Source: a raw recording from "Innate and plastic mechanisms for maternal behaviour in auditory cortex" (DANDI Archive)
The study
Mouse pups away from the nest emit ultrasonic distress calls, and virgin females can learn to retrieve them while co-housed with a mother and litter. The authors imaged excitatory or inhibitory neurons in the auditory cortex of female mice during pure tones, pup calls and calls made faster or slower, to ask how much of the cortex's sensitivity to calls is innate and how experience and oxytocin shape it.

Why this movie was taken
It is a baseline recording from mouse NV36 (C57BL/6), a pup-naive virgin female, before co-housing. Pup calls with changed intervals between syllables were played (the session name includes 61f, listed as a prototype call); sound times are not stored. In vivo two-photon imaging of a calcium indicator (not named) in excitatory neurons; a cell brightens as calcium rises with firing. One grey panel, about 0.26 s per frame, 0-59.14 s, an excerpt (raw frames 115-348 of 2020). A 3-frame running mean (0.8 s) and slight smoothing blur fast changes; contrast is fixed (gamma 0.7). Motion and bleaching are not corrected; scale is not recorded; the picture may be rotated or mirrored.

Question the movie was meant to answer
Do excitatory cells in a pup-naive female's auditory cortex change in brightness while tempo-morphed calls are played, and if so which cells and when?

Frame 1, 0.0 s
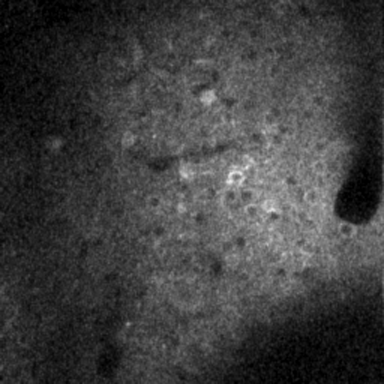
Excitatory neurons in the auditory cortex of a pup-naive virgin female sit here within a dense neuropil of dendrites and axons. Their firing opens voltage-gated calcium channels, and the calcium indicator brightens as it binds the incoming ions; in other cortical recordings this signal rises within a fraction of a second and decays more slowly, so it sums bursts of spikes. Thalamic and local cortical inputs, shaped by inhibition, normally set which cells fire to a sound. Playing calls with altered syllable intervals asks whether these cells already respond to call rhythm before any contact with pups.

At this moment most neurons are probably quiet: many somata barely differ from the diffuse neuropil signal or appear as dark, nucleus-sized gaps. One central cell has a bright cytoplasmic ring around a dark nucleus, the pattern of an indicator kept out of the nucleus, and a few neighbours show fainter rings. Several cells glow more evenly, perhaps because the indicator has entered their nuclei or because the focal plane grazes them. A single frame cannot separate firing from high expression. Blood vessels, which carry no indicator, probably form the large dark gap beside the labelled tissue and the thin dark band crossing it.

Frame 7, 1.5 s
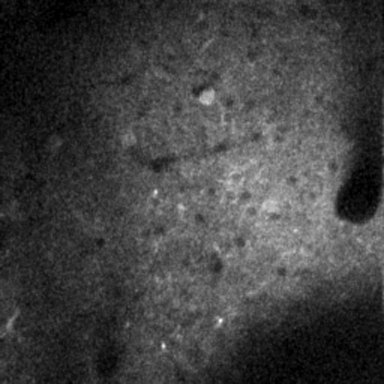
Calcium signals here come and go in individual cells while most of the surrounding population stays close to its starting level. The central ring-shaped neuron fades into the neuropil over about 1.3 s, and the soma just below the left end of the thin vessel dims steadily over the same time. Both probably fired shortly before this excerpt begins and are now clearing calcium. At about 0.8 s the neuron next to the central ring, until then a dark nucleus with a faint rim, lights up around its cytoplasm, then is nearly lost again by 1.5 s. Neighbouring excitatory cells may therefore be active in turn, in brief spike bursts.

Thin processes, probably dendrites or axons, brighten from about 0.3–0.5 s, including ones beside the large dark region, and most are fading by 1.5 s. By then a compact process below the left end of the thin vessel has started to light up. These changes are quick for many calcium indicators, so a small shift in focal depth could contribute. Without sound times, spontaneous firing and call-evoked responses cannot be told apart.

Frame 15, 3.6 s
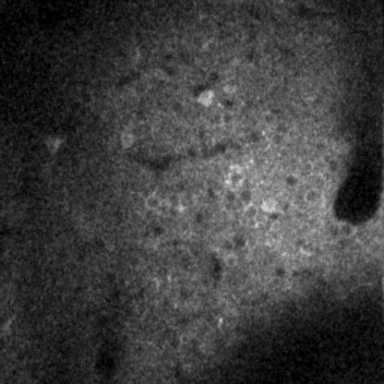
A compact process below the left end of the thin vessel probably carries a strong, brief calcium rise, the clearest event of this interval. It brightens from about 1.3 s, outshines most somata by 2.3 s and is almost gone by 3.3 s, leaving a faint ringed soma beside it. The dark nuclei around it keep their pattern throughout, so calcium entry explains the flash better than a shift in depth. It may be a dendrite or axon cut where it crosses the plane, and its parent cell cannot be identified.

The plane does move slightly: the thin vessel's outline changes, and calcium cannot redraw a vessel that holds no indicator. The central neurons' rings, which weaken and then sharpen together by 2.8–3.3 s, are therefore ambiguous, and my earlier idea that neighbours fired in turn stays tentative. A triangular soma far from them brightens around 3.0–3.6 s, a possible weak calcium rise, while the last of the process at the tissue's opposite edge fades. The evenly filled soma beside the upper dark gap stays bright throughout, which fits high indicator content or sustained calcium better than a brief burst.

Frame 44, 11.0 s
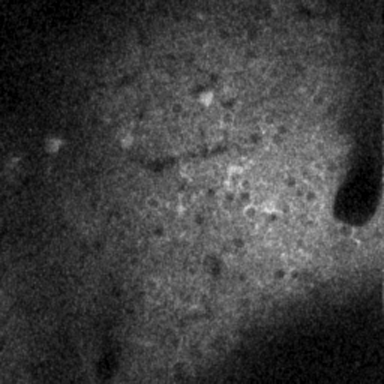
Two excitatory neurons give the clearest candidates for somatic firing so far. One, near the centre, has a cytoplasmic ring and a short attached process that are faint at 6.1 s but bright by about 7 s, while the paler soma beside it keeps its shape and brightness. A depth shift alone should have altered both, so spike-driven calcium entry is the likelier cause. The ring is weak at 8.4 s, strong again at 9.5–9.7 s and intermediate at 11.0 s, which could mean a second burst, although the paler soma flattens to a crescent at 8.4 and 11.0 s, so the plane is also moving. The other is the far-lateral triangular soma: its calcium builds over about a second to a peak near 10.2 s and is falling by 11.0 s, a rise and decay expected of a burst.

Several thin processes below the central cell brighten at 7.2 s and mostly fade by 9.7 s; another beside the large vessel is bright at 8.4–9.7 s. These may be active dendrites or axons, perhaps sharing input. Most dark-nucleus neurons stay unlit, so activity appears sparse, and a call cannot be assigned as its trigger.

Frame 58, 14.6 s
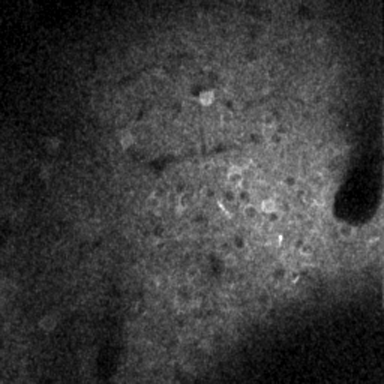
Calcium probably rises in a few short stretches of dendrite or axon here, with only weak signs of firing in cell bodies. The compact process below the left end of the thin vessel, the one that flashed near 2.3 s, flares again: it is absent at 11.5 s, outshines every soma by 12.3 s and stays bright to 13.3 s. Its return in the same place and orientation about ten seconds later favours a neurite that is repeatedly active over a passing change in depth, but its parent cell cannot be identified. The soma close under the vessel brightens weakly near 11.5 s, with a faint process toward the central ring, and fades by 12.8 s.

By 14.1 s the compact process has gone and others have appeared: an oblique one near the central cells, a compact one below the pale soma, and fainter ones nearby. A dark vertical vessel branch comes into view in the same frame, so the focal plane has shifted a little and may simply have brought these neurites into focus. The far-lateral triangular soma keeps dimming, as expected while it clears the calcium of its burst near 10 s.

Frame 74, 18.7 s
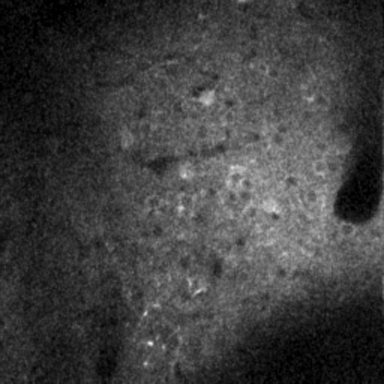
One excitatory neuron just below the left end of the thin vessel probably fires a burst here, a clearer candidate than the earlier ring-shaped cell. Its soma is barely seen at 14.6 and 15.4 s, appears by 15.6–15.9 s and peaks near 16.6 s with a bright process reaching toward the central ring-shaped neuron. A rise within about a second and a slower decay fit spike-driven calcium entry, then clearance. The process fades within about a second, well before the soma. By 17.4 s the neighbouring cells look much as they did at 14.6 s, and this soma is still there. It dims to about 18.2 s and then brightens a little again by 18.7 s, perhaps a second, weaker burst.

The oblique neurite does not return with that layout, so its calcium may have fallen. A soma isolated at the tissue's lower lateral edge glows faintly near 15.1 s. By 18.4 s short processes and puncta cluster far below the central cells, but upper somata also change, so depth remains a rival explanation there. No call can be assigned.

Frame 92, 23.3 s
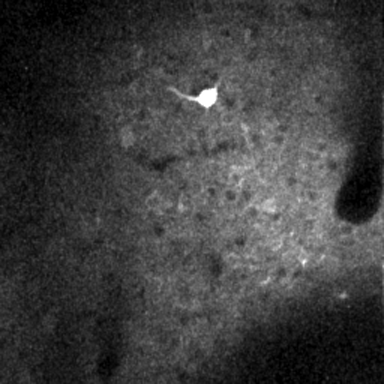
The evenly filled excitatory neuron beside the upper dark gap fires what is probably a strong burst, the clearest activity so far. Its soma holds a steady, moderate brightness until 22.5 s, then saturates the display by 23.0–23.3 s, as one long process and a shorter one on the opposite side light up with it. The thin vessel's outline changes little, the soma stays in place and most neighbours do not brighten, so depth cannot explain this jump. In other cortical neurons, spikes travelling back into dendrites admit calcium there too. The large rise argues against my earlier option of sustained high calcium; its resting glow more likely reflects high indicator content.

The compact process below the thin vessel's left end flares for a third time, peaking at 22.0 s. Its three onsets, near 1.5, 11.8 and 21.6 s, are about ten seconds apart, as an input repeated on a regular schedule would produce, although three events prove little. The neuron below that end of the vessel fades by 21.0 s. The isolated soma at the lower lateral edge reappears by 19.5 s and dims over about two seconds, possibly another burst. Short neurites far below the pale soma brighten at 23.3 s, but depth could contribute. Activity remains sparse, with no call assignable.

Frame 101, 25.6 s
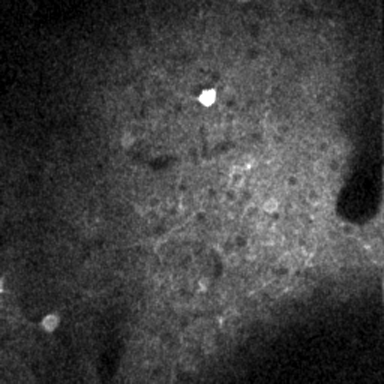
The neuron isolated beyond the dark vertical band at the tissue's lower edge, which glowed weakly near 15 and 19.5 s, now probably fires a stronger train of spikes, its calcium building over about 1.5 s. Its soma is faint at 24.1 s, then brightens steadily to 25.6 s, with a paler centre in keeping with an indicator concentrated in cytoplasm. From 24.6 s it keeps nearly the same size and place, which favours calcium entry over a cell drifting into focus. Another bright structure appears at the field's edge nearby by 25.6 s, but it is too cut off to identify.

The strongly active upper neuron still saturates the display, hiding any somatic decay, while its processes fade from 24.1 s. Thin dendrites often clear calcium faster than somata because of their high surface-to-volume ratio, but the thin vessel's outline also changes, so they may have left focus. The central ring's return by 24.8 s and a long, fine neurite at 25.6 s are equally ambiguous. These bursts start at different times, and neither can be tied to a call.

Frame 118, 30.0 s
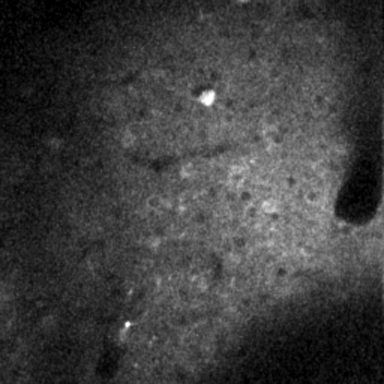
Several excitatory cells become active almost together here, led by a strong burst in a neuron beside the central group, whose calcium briefly fills much of its dendritic tree. Its soma and several radiating dendrites stand out by 26.1–26.4 s. By 27.1 s most branches have faded, while the soma holds its place and dims gradually to a faint patch at 30.0 s. This faster dendritic loss fits their high surface-to-volume ratio. The fine neurite I called ambiguous at 25.6 s follows the same path as its longest dendrite, so it was probably the start of this event. The far-lateral triangular soma and two short neurites toward the large vessel rise within about 0.3 s of this cell. A shared input could explain that, sound-driven or internal, but so could chance.

The isolated lower neuron fades over about three seconds, completing its transient. The upper soma stays near saturation, and its long dendrite lights again at 27.6 s, so it probably fires further spikes before it finally dims at 30.0 s. At 29.2 s a soma below the thin vessel brightens with a process toward the central ring; it is probably the cell that fired near 16.6 s, now bursting again. Most neurons stay unlit, so this is a small group rather than a population-wide response, and no call can be assigned.

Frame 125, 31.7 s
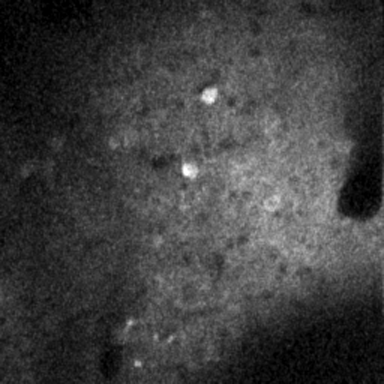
The neuron below the left end of the thin vessel probably fires again here, with calcium rising together in its soma and in the process that reaches toward the central ring. Both brighten from 30.2 s; the process peaks at 30.7 s and is fading by 31.2 s, while the soma stays bright to 31.7 s. The surrounding nuclei and the vessel keep their pattern between 29.2 and 30.5 s, so the dip at 30.0 s probably separates two bursts rather than hiding one. The upper soma dims, with a slight rise near 31.2 s, consistent with slow calcium clearance and perhaps a few more spikes.

From about 31 s the focal plane itself starts to move: the thin vessel's outline breaks up and the dark nuclei change together. The active soma looks rounder and brighter in those frames, so part of its last rise may be a cut through a fuller section of the cell. The pale central soma likewise changes from a filled patch to a clear ring around a darker centre, so its even look probably came from a grazing focal plane rather than indicator in the nucleus. The central ring's fading, the fine neurites flickering near the large vessel at 30.5–31.2 s and the fainter lateral somata are ambiguous for the same reason. No call is assignable.

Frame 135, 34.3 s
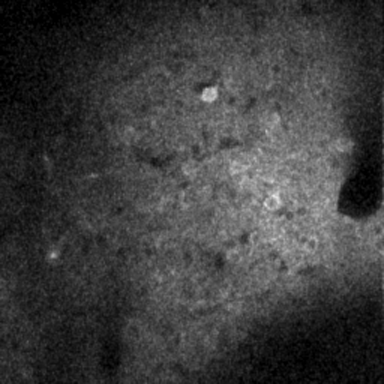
Some of the lateral tissue becomes active again as calcium clears from the neuron below the thin vessel. That neuron stays bright to 32.5 s, falls by about half by 33.0 s, lingers in place as a pale disc to 33.8 s and is nearly lost at 34.3 s. Its burst has probably ended. The upper soma dims more slowly, continuing its long recovery. The brain has settled at a slightly different depth since about 32 s: the vessel, dark nuclei and central rings keep a new layout, and the pale central soma stays a sharp ring. Cells seen only now may therefore have been just out of focus before.

Far laterally, a compact spot with a faint process appears at 32.5 s and is bright from 33.0 s; two short neurites join it at 33.0 s and fade by 34.3 s, while the spot persists. Its rise follows the depth change by about half a second, which leaves room for real calcium entry, and the near-shared onset suggests branches of one firing neuron or several cells sharing input. The compact process below the vessel's left end also shows a small, brief rise near 32.5 s, about ten seconds after its last flare. The neurites near the lower dark band are fading by 33 s. No call can be assigned.

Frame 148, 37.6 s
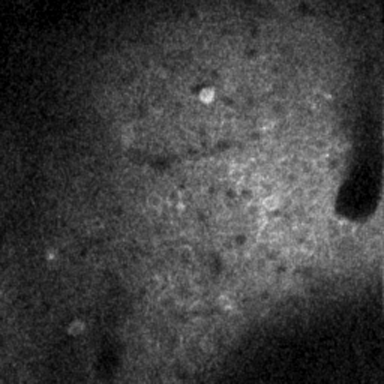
Several structures show a calcium rise almost together near 34.8 s: the upper neuron, a set of fine neurites around the pale central soma, and a lateral soma. The upper soma, still recovering, brightens again from 34.6 to 35.1 s as a ring around a slightly darker centre, probably a renewed burst. Its nucleus therefore seems to hold somewhat less indicator than the cytoplasm, despite its even look at other depths. Around the pale soma, two oblique neurites, a small spot and a compact segment rise within about 0.15 s of one another, peak at 35.3–35.8 s and are mostly gone by 36.6 s. The vessel, the nuclei and the pale soma's ring keep their displaced layout during this time, so calcium is the better explanation. The neurites may be branches of one out-of-plane neuron or co-active inputs.

The lateral soma lies between the isolated lower neuron and the dark band and is a different cell; it stays visible at 37.6 s and is probably in view only because the plane is displaced. More neurites appear nearer the large vessel at 35.8 s, and one spot persists to 37.1 s. By 37.6 s the plane has largely moved back, making the new process below the pale soma ambiguous. The shared onset could reflect common input, but no call can be assigned.

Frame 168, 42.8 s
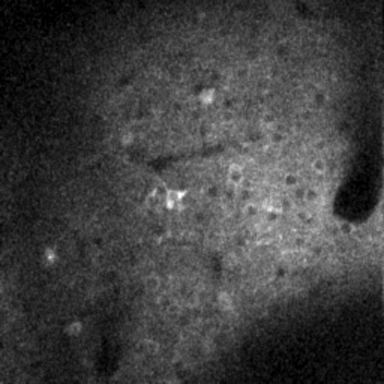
A tight group of bright profiles below the thin vessel's left end probably reflects strong firing in the last second. Faint rings occupy this spot at 42.0 s; by 42.8 s two or three neighbouring profiles are very bright, with a fine process reaching toward the vessel. The vessel outline and dark nuclei sharpen in the same frame, after several seconds of unsteady focus, so depth shaped what is seen, but most rings nearby gain far less brightness. They may be several co-active cells or parts of one soma around its dark nucleus. The compact process beside them, which has flared about every ten seconds, brightens weakly at 42.5 s as well.

Earlier, a compact process or small soma near the large vessel flares from 38.3 s, peaks at 39.4 s and is nearly gone by 41.0 s, probably one calcium transient. The pale lateral soma beside the dark band brightens again near 41.2 s, and a small profile beyond the vessel's left end lights by 42.0 s. At 42.0 s the far-lateral spot shows two diverging processes, so it is probably a soma with dendrites. A lower soma with a process appears then too; both cells' processes are lost by 42.8 s, through clearance or defocus. The upper soma is close to its resting level. No call can be assigned.

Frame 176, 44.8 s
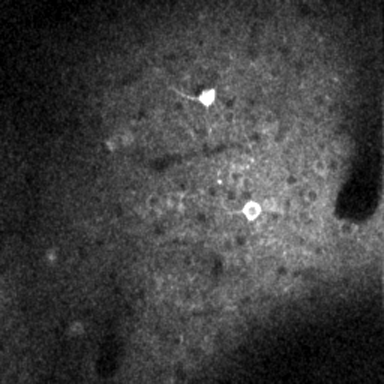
Two excitatory neurons probably burst within half a second of each other here, the closest pairing so far of two very bright somata. The upper soma, recovered from its 23.3 s burst, brightens at 44.0 s and saturates the display by 44.5 s, with its long lateral dendrite lit again and a fainter one descending by 44.8 s. The neuron touching the pale central soma, probably the cell that brightened near 7 s, shows only a thin cytoplasmic ring at 43.8–44.0 s; its steep rise comes about 0.45 s after the upper cell's, and it too saturates, with processes on both sides.

Depth may explain that ring's first appearance, but the pale soma and thin vessel change little from 44.0 s, so the steep rises are probably calcium entry. Fine puncta between the thin vessel and this cell also light up, perhaps active boutons or dendrites in cross-section, and the small profile beyond the vessel's left end brightens at about the same time. These cells could share input, sound-driven or internal, as at 26 s and near 34.8 s, or coincide by chance; most neighbours stay unlit.

The group below the vessel's left end drops sharply by 43.5 s, as its burst ends or it leaves focus.

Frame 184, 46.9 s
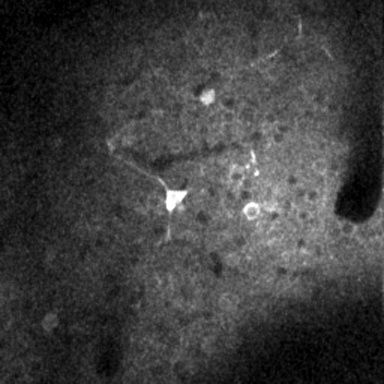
The bright group below the thin vessel's left end now resolves into one excitatory neuron, which probably bursts about two seconds after the pair. It is lost among faint patches at 45.8 s, shows a cytoplasmic rim by 46.1 s and saturates the display by 46.6 s as a triangular soma, a shape typical of pyramidal cells. A long dendrite passing the vessel's left end and a shorter opposite process light up with it, so calcium probably rises through much of the cell. The profiles at 42.8 s occupied the same outline, with a process along the same path, so they were probably parts of this soma in an earlier, weaker burst. The vessel changes too little for depth to explain the jump.

The earlier pair recovers. The upper soma drops below saturation within about two seconds, far sooner than after 23.3 s, suggesting a weaker burst, and its dendrite fades first. The neuron touching the pale soma stays very bright until about 46 s, then dims back to a clear ring. The isolated lower neuron, dark since about 30 s, glows again from 45.6 s.

Short neurites near the touching cell and beside the large vessel brighten by 46.6 s, perhaps through shared input with the triangular cell. No call can be assigned.

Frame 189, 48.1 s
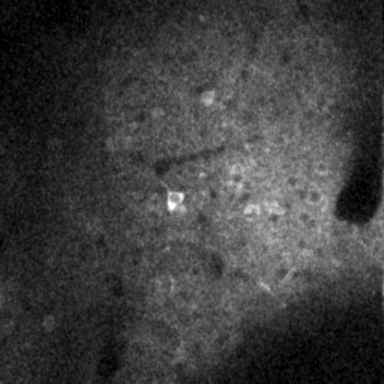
Calcium now clears from the triangular neuron, and its dendrites recover well before its soma. The long process and the shorter opposite one fade by 47.4 s, while the soma stays bright and only drops enough by 48.1 s to show a darker nucleus inside a cytoplasmic ring. The solid look at its peak was therefore probably display saturation, not indicator in the nucleus. The dendrites' high surface-to-volume ratio probably explains their faster loss; the vessel outline changes little by 47.4 s.

The neurites beside the large vessel and the puncta near the thin vessel fade over the same half second or so. Having brightened with the triangular cell too, they may share its input, though branches of one unseen cell remain possible.

The plane then shifts: by 47.9 s the neuron touching the pale soma changes from a ring to a crescent, and the thin vessel sharpens by 48.1 s. The two neurites appearing near the lower dark band are thus ambiguous. No new soma clearly fires, and no call can be assigned.

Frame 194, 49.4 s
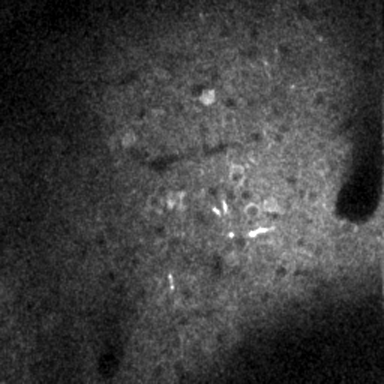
Calcium rises strongly in a scattered set of neurites around the central cells, while no nearby soma clearly bursts. Two short oblique processes, a compact spot and a thicker segment below the ring-shaped neuron touching the pale soma emerge at 48.4–48.6 s, then outshine every soma from 48.9 to 49.4 s. That neuron's crescent opens into a ring as they appear, so a depth shift may have helped reveal them; but the ring then stays stable while they intensify, which favours calcium entry. The same four-part arrangement lit up together near 35 s, when the plane lay at a different depth and each piece was displaced, as slanting branches cut at two levels would be. They are therefore probably dendrites of one out-of-plane neuron that fires repeatedly, though co-active inputs remain possible. The two pieces seen at 14.1 s do not match this arrangement and probably belonged to something else.

A separate segment farther below brightens with them but fades sooner, already weakening by 49.4 s; it may belong to another cell. The triangular soma continues its recovery, dimming to patches, and the two neurites near the lower dark band disappear through clearance or defocus. Whether a call triggered this is unknown.

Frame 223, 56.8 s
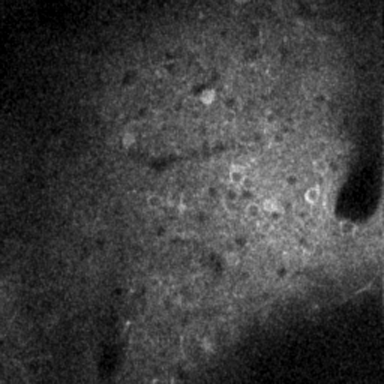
The triangular neuron below the thin vessel's left end probably fires twice more in this interval, and two other excitatory cells become active later in it. The triangular soma, nearly faded, brightens modestly at 50.2 s, clears by 52.0 s and rises again to a peak near 54.0 s. Nuclei and vessel look alike at 52.2, 53.8 and 54.5 s, so calcium entry explains the last rise better than depth. The compact process beside it flares just before, peaking at 53.3 s. That is its sixth rise, each starting about ten seconds after the one before, so a regularly repeated input is plausible; without sound times it cannot be matched to the calls.

The scattered neurites around the central cells recover, weaker at 50.7 s and gone by 52.0 s. A small profile beyond the vessel's left end lights at 52.0 s. A soma at the tissue edge next to the large unlabelled region, far from the isolated neuron and not active before, rises within half a second to a peak at 55.0 s and decays by 56.8 s, probably one burst. By 56.8 s the neuron beside the large vessel probably fires: its cytoplasmic ring and a short attached process brighten sharply while its nucleus stays dark. Most other cells remain quiet.

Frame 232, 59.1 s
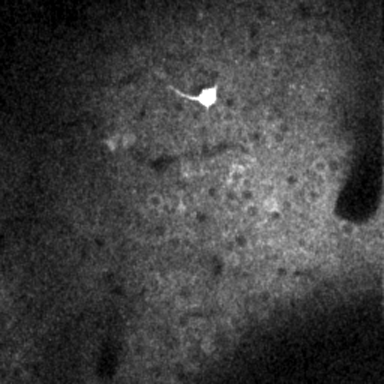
The upper excitatory neuron probably fires its third strong burst of the excerpt, after those near 23.3 and 44.5 s and a weaker one near 35 s. Its soma holds a moderate resting brightness until 57.9 s, then saturates the display by 58.4 s, with its long lateral dendrite and a short process opposite lit through 59.1 s. The soma stays in place and the central cells change little, so calcium entry explains this far better than depth. The uneven gaps between the strong bursts, about 21 and 14 s, show no fixed rhythm, unlike the compact process that has flared about every ten seconds.

The neuron beside the large vessel recovers meanwhile: its ring falls sharply by 57.3 s and is faint by 58.4 s, suggesting a brief, modest burst. By 58.9 s the small profile beside the pale far-lateral soma brightens once more, as it did at 42.0, 45.8 and 52.0 s, so it is probably a repeatedly active cell or process. The fine neurites at the lower tissue edge disappear by 58.4 s, possibly through defocus. Individual cells thus fire repeatedly in this pup-naive cortex, but no call response is shown.

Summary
Excitatory neurons in this pup-naive auditory cortex fire sparsely, mostly on separate schedules but with a few small groups rising together. Spikes open calcium channels; the indicator then brightens until the cell clears its calcium. Most somata stay as faint cytoplasmic rings around dark nuclei, while a few probably burst strongly. The upper neuron does so near 23.3, 44.5 and 58.4 s, with dendrites lit each time, and more weakly near 35 s. The neuron below the thin vessel's left end probably fires near 16.6 s and 29–32 s. A neuron beside the central group fires at about 26 s. A different, triangular pyramidal-like cell fires near 42.8, 46.6, 50.2 and 54.0 s. The isolated lower neuron is strongest at 25.6 s. Near-coincident rises occur at 26 s, at 34.8 s and, within half a second, at 44.1–44.6 s. Dendrites usually fade before somata. One compact process flares six times about every ten seconds. The focal plane is displaced from about 32 to 37 s and unsteady until 42 s, with smaller shifts elsewhere, so some fainter changes remain uncertain.

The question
The movie answers this partly. Some excitatory cells do change in brightness, and the strongest changes are probably calcium: the upper soma moves from moderate (0.0, 18.7 s) to saturated (59.1 s) while its surroundings stay similar; the neuron below the vessel is bright at 31.7 s; and the triangular cell stands out at 46.9 s where no such soma shows at 18.7 or 31.7 s. Whether calls caused any of this is not answered, because sound times are missing. The compact process is the best candidate for a timed response: its onsets, 1.5, 11.8, 21.6, 32.1, 42.1 and 52.6 s, are 9.8–10.5 s apart. No other structure clearly keeps this schedule, and the strong somatic bursts do not. The movie also cannot show tuning to call tempo, or whether any sensitivity is innate.

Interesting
1. One compact process below the thin vessel's left end rises about every 10.2 s, though two of the six rises are weak and one falls while the plane is displaced. It could be a dendrite or axon driven by a repeated sound, or a slow internal rhythm. In a second excerpt from the same mouse the same spot flares only twice, about 30 s apart. I am confident of the timing, not the cause. The stimulus log would decide.

2. Four neurites around the central cells brighten together near 35 and 49 s in the same arrangement, displaced with depth, without clear firing in a nearby soma. They are probably branches of one out-of-plane neuron, though co-active inputs are possible. Pieces seen at 14.1 s do not match. Fast volumetric imaging with sparse labelling could trace the source.

3. The upper neuron looks evenly filled at rest and stays bright for over eight seconds after 23.3 s. Indicator entering the nucleus, which can accompany long viral expression and poor cell health (PMC4177405), could be involved. But near 35 s it shows a slightly darker centre, and its dendrite relights at 27.6 s, so repeated firing and a grazing focal plane explain much of this. Structural stacks and targeted electrical recording would help.

4. Near 26 s two somata and two neurites rise within 0.3 s, and near 34.8 s the upper neuron, the neurites and a lateral soma do so too. Shared input or chance could explain this. The full recording, with stimulus times and shuffled correlations, would test it.

